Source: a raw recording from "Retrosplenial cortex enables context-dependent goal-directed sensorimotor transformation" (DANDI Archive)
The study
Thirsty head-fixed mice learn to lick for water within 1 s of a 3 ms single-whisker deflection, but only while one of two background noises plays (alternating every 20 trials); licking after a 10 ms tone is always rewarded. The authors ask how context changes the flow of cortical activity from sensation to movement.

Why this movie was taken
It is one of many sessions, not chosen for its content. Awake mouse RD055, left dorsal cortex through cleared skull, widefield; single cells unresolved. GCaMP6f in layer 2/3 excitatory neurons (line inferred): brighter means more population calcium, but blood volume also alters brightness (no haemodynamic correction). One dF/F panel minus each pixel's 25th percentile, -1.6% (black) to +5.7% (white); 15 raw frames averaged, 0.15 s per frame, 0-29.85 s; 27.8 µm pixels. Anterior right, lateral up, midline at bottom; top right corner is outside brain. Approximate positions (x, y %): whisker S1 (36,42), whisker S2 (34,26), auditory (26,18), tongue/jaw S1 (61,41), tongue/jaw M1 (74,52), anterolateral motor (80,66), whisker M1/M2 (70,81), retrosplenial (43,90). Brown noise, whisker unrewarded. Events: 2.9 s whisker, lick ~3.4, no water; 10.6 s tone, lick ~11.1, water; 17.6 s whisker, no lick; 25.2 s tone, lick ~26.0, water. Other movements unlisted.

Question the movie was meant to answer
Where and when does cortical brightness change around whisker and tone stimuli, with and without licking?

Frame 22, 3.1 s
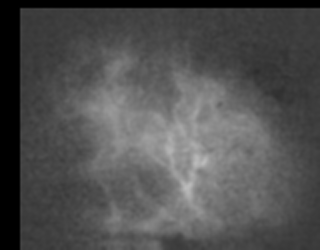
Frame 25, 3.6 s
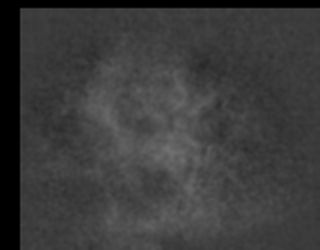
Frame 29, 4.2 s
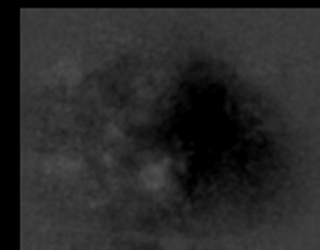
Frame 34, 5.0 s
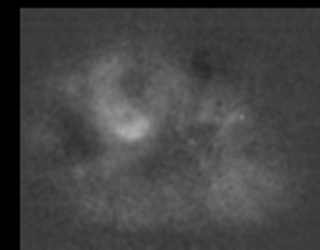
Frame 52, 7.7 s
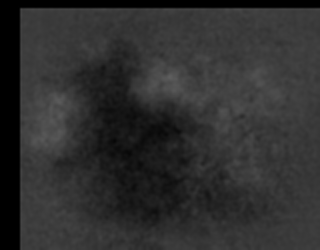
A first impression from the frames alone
Licks share one vessel fingerprint, while unlisted large events show a different one. Seen: around all three licks the same V-shaped vessel tree and a jagged midline strip turn bright along their whole width (3.1-3.3, 10.9, 26.4 s), starting before the lick in the first two trials. At 22.9 and 28.9 s, without listed licks, vessels instead show relief-like paired edges and radiating dark lines, nearly the same at both times. Inference: at least two mechanical modes exist. Uniformly bright vessels fit a change of depth/focus or fast loss of venous blood; paired edges fit sideways shift. The first might mark jaw opening or body bracing to lick, the second limb or postural movement. If so, a lick-locked artefact is built into every lick-versus-no-lick comparison.

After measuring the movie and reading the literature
Midline brain vessels brighten around mouse licks
In brain-surface movies of thirsty mice, vessels that run to the midline turned bright around 10 of 11 listed licks in four mice, usually just before the lick was recorded, but the same pattern also appeared at times with no listed lick, and whether it is loss of blood or brain movement was not tested.

Two decisive tests could not be run: no calcium-insensitive movie with licks was available, and there was no reflectance channel or body video. What follows therefore establishes a pattern, not its cause.

When this mouse licks, a V-shaped vessel tree and the midline strip become bright. A template from two licks finds the third in 3 of 3 cases (r 0.41-0.57), and none of 137 windows away from licks comes that close. The no-lick whisker trial shows nothing. The first reader said the change led two licks; its half-maximum leads all three.

Including four other movies with licks, it appears around 10 of 11 listed licks in four mice. Leave-one-out testing was possible for nine, all of which repeat and reach half-maximum about 0.05-0.55 s before the lick. Two of these leads, in RD045, are near the timing error. The exception matters: in another session of the same mouse the pattern is weak and late, and as strong at two moments without a listed lick. In RD039 it was already rising before the tone.

The proposed split into two movement modes does not hold well. At 22.8 s the same V is bright one frame before the relief pattern, and its contrast at 22.95 and 28.95 s approaches lick values. These events add a sideways shift; in RD045 and RD049 shift-like edges accompany the licks themselves. A shared vessel brightening plus variable shift fits better.

The likeliest cause, at about even odds, is veins briefly losing blood. At two of three licks the lateral tree that later darkens is spared; at the third it is already dark. In RD039 medial vessels are bright while lateral ones darken, though those masks came from the same frames. A tilt strongest near the midline remains possible, and movement signals do rise at licks in two mice. Off-lick contrast also follows overall brightness (r 0.56).

The nearest known result is early haemoglobin loss in sagittal-sinus draining veins at locomotion onset (PMC11931294). Licking is already named as a strong driver of brain movement (PMC12119086). Only the licking circumstance is left as new.

The source paper, as far as read, does not describe this, uses separate GFP and tdTomato controls, and focuses on the first 120 ms. Here half-maximum comes 0.2-0.4 s after the stimulus, so later comparisons and pixels over vessels are at risk, not every comparison.

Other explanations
1. Depth, tilt or focus change without blood loss (about 0.3). For: fast; corner signal at licks 0.30 vs 0.07 (RD045) and 0.40 vs 0.14 (RD049; off-lick 99th percentile 0.36); relief edges at licks. Against: the lateral tree is spared at licks 1 and 2 in main; corner signal hardly changes in main (0.048-0.056 vs 0.044); medial vessels stay bright about 2 s in RD039 while lateral ones are dark. A tilt strongest at the midline is not excluded.
2. Pure sideways shift (about 0.05). Against: gradient coefficients at main licks are about a tenth or less of V. The template may itself contain shift.
3. Scattered calcium light looking larger over dim vessels, or brightness alone (about 0.1). For: contrast correlates with mean brightness off-lick (r 0.56). Against: of 21 bright off-lick frames, those above 0.3% are mainly at 22.8-22.95 s and 28.8 s onward; bright frames near 15 and 19.5 s lie around 0-0.25%; at 11.4-11.7 s contrast stays 0.88-0.47% while surroundings fall to -0.44%.
4. Two discrete movement modes, as proposed (about 0.05). Against: V and shift coexist in both unlisted events and, in RD045/RD049, at licks. Unlisted events may include licks, since only first trial licks are listed.
These four and the main explanation are not exclusive; mixtures are likely. Separately, stimulus-locking rather than lick-locking is unlikely for whisker trials, but no no-lick tone trial was available.

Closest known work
Nearest: PMC11931294 (opened, passages; Eyre et al. 2025). Same: large draining veins of the sagittal sinus in awake mice show a fast early haemoglobin decrease at movement onset, before arterial rise. Differs: locomotion, not licking; haemoglobin spectroscopy, not fluorescence. What is left as new is only the circumstance: a repeatable midline-vessel brightening in fluorescence around cued licks.
PMC12119086 (opened, passages). Same: GFP rises about 1% at locomotion onset, attributed to vessel constriction; licking and chewing named as strong drivers of brain movement. Differs: two-photon, no lick-locked vessel map.
PMC4181491 (opened, meeting abstract). Same: dural vessels mostly constrict in locomotion. Differs: pial veins dilate; no licking.
PMC7318612 (search result only, not opened): z-motion artefact correction.

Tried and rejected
High-pass contrast energy rises at licks in RD049, RD045, RD039 but mixes arteries, relief and rim. PCA separated a slow lateral dark-vessel mode from a fast V mode peaking at licks and at 22.95 s. The V of main mapped onto RD055's second session at zero shift: r 0.33-0.35 at 26.25-26.4 s, after the 25.9 s lick, 0.34 at 10.35 s and 0.30 at 4.2 s without one; amplitude 7.0 versus 14.8-17.6 in main. GFP: left-medial vessel bright at 0-0.15 s (+0.4%), mask drawn from those frames, so illustrative only; relief at 12.45 s. Stem profiles could not separate blur from blood loss.
PROCESSING: percentile subtraction is a constant per pixel and a fixed F0 cannot create a transient, though a low F0 over vessels may magnify one. Averaging 15 raw frames blurs timing by up to 0.15 s, hides lick-cycle motion and can mix shift directions into an apparently uniform vessel; lick times are rounded. One 30 s excerpt per session gives small counts. Main-movie display saturation affects frames 194-200. Searches for abdominal coupling gave no relevant hit.

